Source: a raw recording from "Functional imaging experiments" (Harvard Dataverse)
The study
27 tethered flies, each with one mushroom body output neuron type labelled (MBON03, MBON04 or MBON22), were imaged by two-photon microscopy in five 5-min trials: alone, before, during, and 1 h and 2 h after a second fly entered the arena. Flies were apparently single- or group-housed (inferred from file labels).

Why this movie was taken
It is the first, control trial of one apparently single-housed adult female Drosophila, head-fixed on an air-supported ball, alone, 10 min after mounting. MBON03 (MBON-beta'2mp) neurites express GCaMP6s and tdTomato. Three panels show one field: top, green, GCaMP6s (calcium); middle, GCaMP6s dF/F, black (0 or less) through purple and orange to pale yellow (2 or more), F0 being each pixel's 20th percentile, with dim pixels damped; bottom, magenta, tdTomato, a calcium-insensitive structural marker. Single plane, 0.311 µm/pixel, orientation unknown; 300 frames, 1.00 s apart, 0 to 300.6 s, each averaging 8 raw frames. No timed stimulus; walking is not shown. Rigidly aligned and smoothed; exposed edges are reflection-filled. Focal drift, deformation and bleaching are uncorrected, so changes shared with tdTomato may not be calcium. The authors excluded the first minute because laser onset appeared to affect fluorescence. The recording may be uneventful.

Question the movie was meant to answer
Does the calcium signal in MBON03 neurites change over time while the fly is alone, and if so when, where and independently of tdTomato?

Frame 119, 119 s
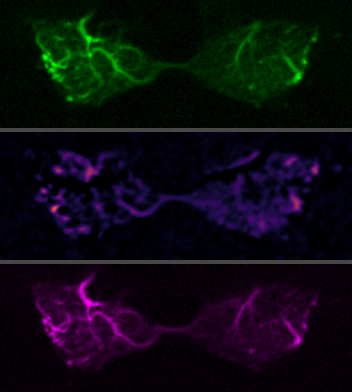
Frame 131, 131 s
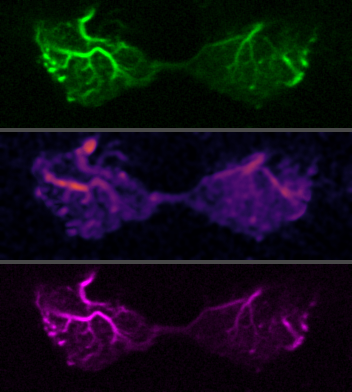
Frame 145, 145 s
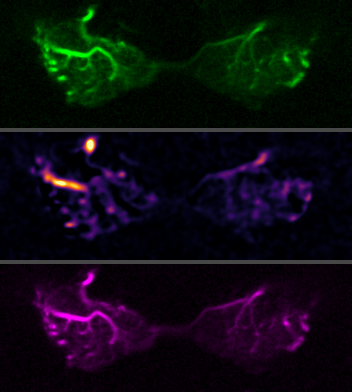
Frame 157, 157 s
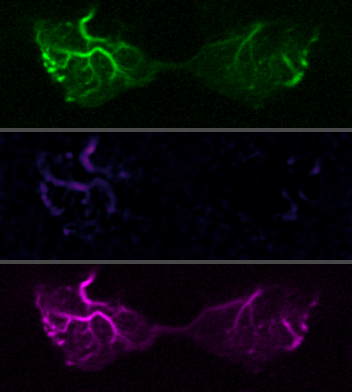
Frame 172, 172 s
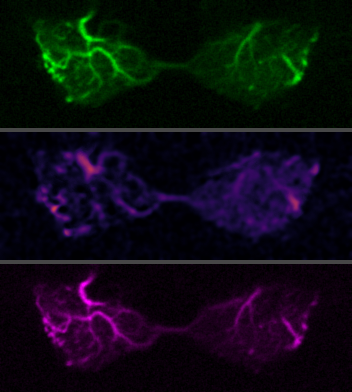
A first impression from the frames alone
Repeated order of brain pose within calcium episodes: onset near the loop or trunk-base plane, decline near the thick-branch plane. Seen: several episodes begin with the trunk base or midline loop in focus (119, 163, 234, 257 s) and are later seen with the thick branch and trunk tip in focus as the diffuse signal wanes (145, 188, 280 to 283 s; weaker at 240 s). The opening minute also has raised calcium in the thick-branch plane and loses it near the time calcium reaches its low. The notes treat pose as a nuisance at each moment, but its order within episodes looks non-random. Inference: a posture, muscle or haemolymph-pressure change may lag neural activity by several seconds, so pose and calcium trace a loop rather than a line. This would be compatible with the near-zero instantaneous correlation of diffuse GCaMP6s with tdTomato. The order is not universal: 248 s shows the loop plane with low calcium, and 242 s lies between poses.

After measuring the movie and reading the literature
Brain position tracks rising and falling calcium
In five recordings of one tethered fly, the position of the brain relative to the focal plane was weakly to moderately related to whether calcium in a memory-centre output neuron was rising or falling, but the full sequence of shifting at a calcium rise and then returning held at 6 of 6 rises in this recording and only 11 of 30 in the other four.

What could not be tested comes first: no behaviour trace, z-stack, calcium-insensitive green control or second fly was available, so the cause is open and everything here concerns five trials of one animal.

MBON03 is active in episodes while this fly is alone, and its brain does not stay still. The first reader saw episodes start with the midline loop and trunk base in focus and wane with the thick branch and trunk tip in focus.

In this movie that is right. Scoring pose from tdTomato alone, three of four named onsets are clearly loop-ward and all four named waning frames are thick-branch-ward. At 6 of 6 detected rises pose moves loop-ward, then returns. Pose follows whether calcium is rising or falling (r = -0.45) rather better than how high it is.

The sequence does not travel. In the fly's other four trials it holds at 11 of 30 rises, and pooled counts of a loop-ward move (22 of 36) or a return (22 of 36) do not beat chance (p = 0.13, 0.07). What repeats is looser: pose relates to calcium rate with the same sign in 5 of 5 trials, and the brain is on the loop side of its mean at 27 of 36 rises (p = 0.001). Pairing one trial's pose with another's calcium removes the relation.

Is it focus? Not mainly, but focus is not excluded. At 25 strong rises green climbs about 0.29 log units and tdTomato about 0.02. The relation survives look-alike-frame correction in four of five trials, failing at 2 h. Against this, tdTomato brightness shows a weaker relation of the same sign, and frames of similar pose do have somewhat more similar calcium. A mock green channel with fixed gain does not reproduce it, though that cannot mimic unseen axial differences. Frame averaging or smoothing is unlikely to be the source: the unsmoothed ratio gives the same sign in all five.

The reader's mechanism, posture lagging activity by seconds, is not supported at onset. Pose is displaced at the half-rise in 21 of 25 and one second earlier in 16 of 25, so it coincides and perhaps leads. In 'before', plane and calcium jump together at frames 64-66 and 94-97. A behavioural event that both moves the brain and starts the episode would explain this; that is inference.

Nearest known work shows mushroom-body activity around walking and nerve-cord deformation during behaviour. The source paper was not found; the record is silent. New at most is the pose-rate relation in one fly. Its use is as a caution: near-zero instantaneous correlation with tdTomato does not show that calcium is independent of movement.

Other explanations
1. Focal-plane artefact (about 18% as the main cause; some contribution likely). For: tdTomato brightness rate has the same sign in 5 of 5 trials (-0.11 to -0.23, p<0.05 in 4); tdTomato level follows pose at 0.74 in 1 h; pose alone predicts calcium in 2 h (R2 0.33) and that trial fails pose matching; in 'during' fast jitter gives -0.076 of a 0.365 range; look-alike frames have more similar calcium than random pairs in every trial (0.09-0.15 vs 0.11-0.23). Against: tdTomato nearly flat at onset, survival of pose matching in 4 of 5, static-gain mock green null in 4 of 5 (2 h: r = -0.16, p = 0.01, but range only 0.008).
2. Reader's version: neural activity drives posture, muscle or haemolymph pressure with a lag of seconds (about 10%). For: order 6 of 6 here; positive cross-correlation at +9 to +12 s in alone, during and 1 h. Against: those peaks do not pass the search-wide null when high-passed (p 0.13-0.17); return 16 of 30 elsewhere; pose moves by the time calcium rises.
3. Chance from autocorrelated traces and post hoc axis (about 12%). For: discovery movie carries the order; few onsets. Against: shifts, mismatched trials.
4. Brain or head movement itself excites the neuron (about 5%); same timing as the leading account, not separable.

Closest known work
Nearest: PMC10168698 (opened, passages): whole-brain light-field imaging in flies; global activity rises with walking, and some mushroom-body compartments have trials with an increase before walk onset. Same: movement-linked episodes. Differs: movement is corrected for, no brain pose against calcium rate, not MBON03 alone.
PMC6197219 (opened, passages): the ventral nerve cord moves and deforms during behaviour, registered away using GCaMP6s/tdTomato. Same: behaviour deforms the nervous system of tethered flies. Differs: nerve cord, no relation to calcium phase in passages read.
PMC7318612 (opened, passages): mouse cortex, locomotion-related z-shifts of microns confound synaptic calcium.
PMC4416108 (opened, passages): M4/6 neurons including MBON-beta'2mp, odour imaging; movement small enough to need no registration.
PMC9536836 (opened, passages): beta'2 circuit; agarose used to limit movement.
PMC12214772 (search abstract only): brain motion as a confound.
Left as new: only the sign-consistent relation of pose to calcium rate, in one fly.

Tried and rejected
Pose against calcium level: sign varies (+0.37, -0.50, +0.20, -0.24, +0.43). Peak-lag cross-correlation: passes the search-wide null only in unfiltered 'during' (p = 0.014). Onset counts: not above chance pooled (loop-ward 22/36, p = 0.13; return 22/36, p = 0.07). Mean return 8-14 s after onset: positive pooled (p = 0.001) but near zero or negative in before and 1 h, p = 0.09 at the strictest threshold. Band split: no fast relation in 1 h (r = 0.01), no 8-40 s relation in before or 2 h (p = 0.2, 0.1), none slower than 40 s anywhere. Isomap depth split by trial and was dropped; each movie's own component gave the same sign in five of five. Image-change motion proxy weak. Raw data processing: 1-s frames average 8 raw frames, so order within 1 s is unresolved; averaging and my smoothing are unlikely to create the relation, since the unsmoothed ratio gives it in five of five (-0.35, -0.25, -0.23, -0.10, -0.25; p<=0.032). Movie smoothing and rigid, in-plane alignment leave axial change uncorrected and could contribute. The dF/F panel was not used. Checks failed on import or syntax errors; rerun as 15 and 33.

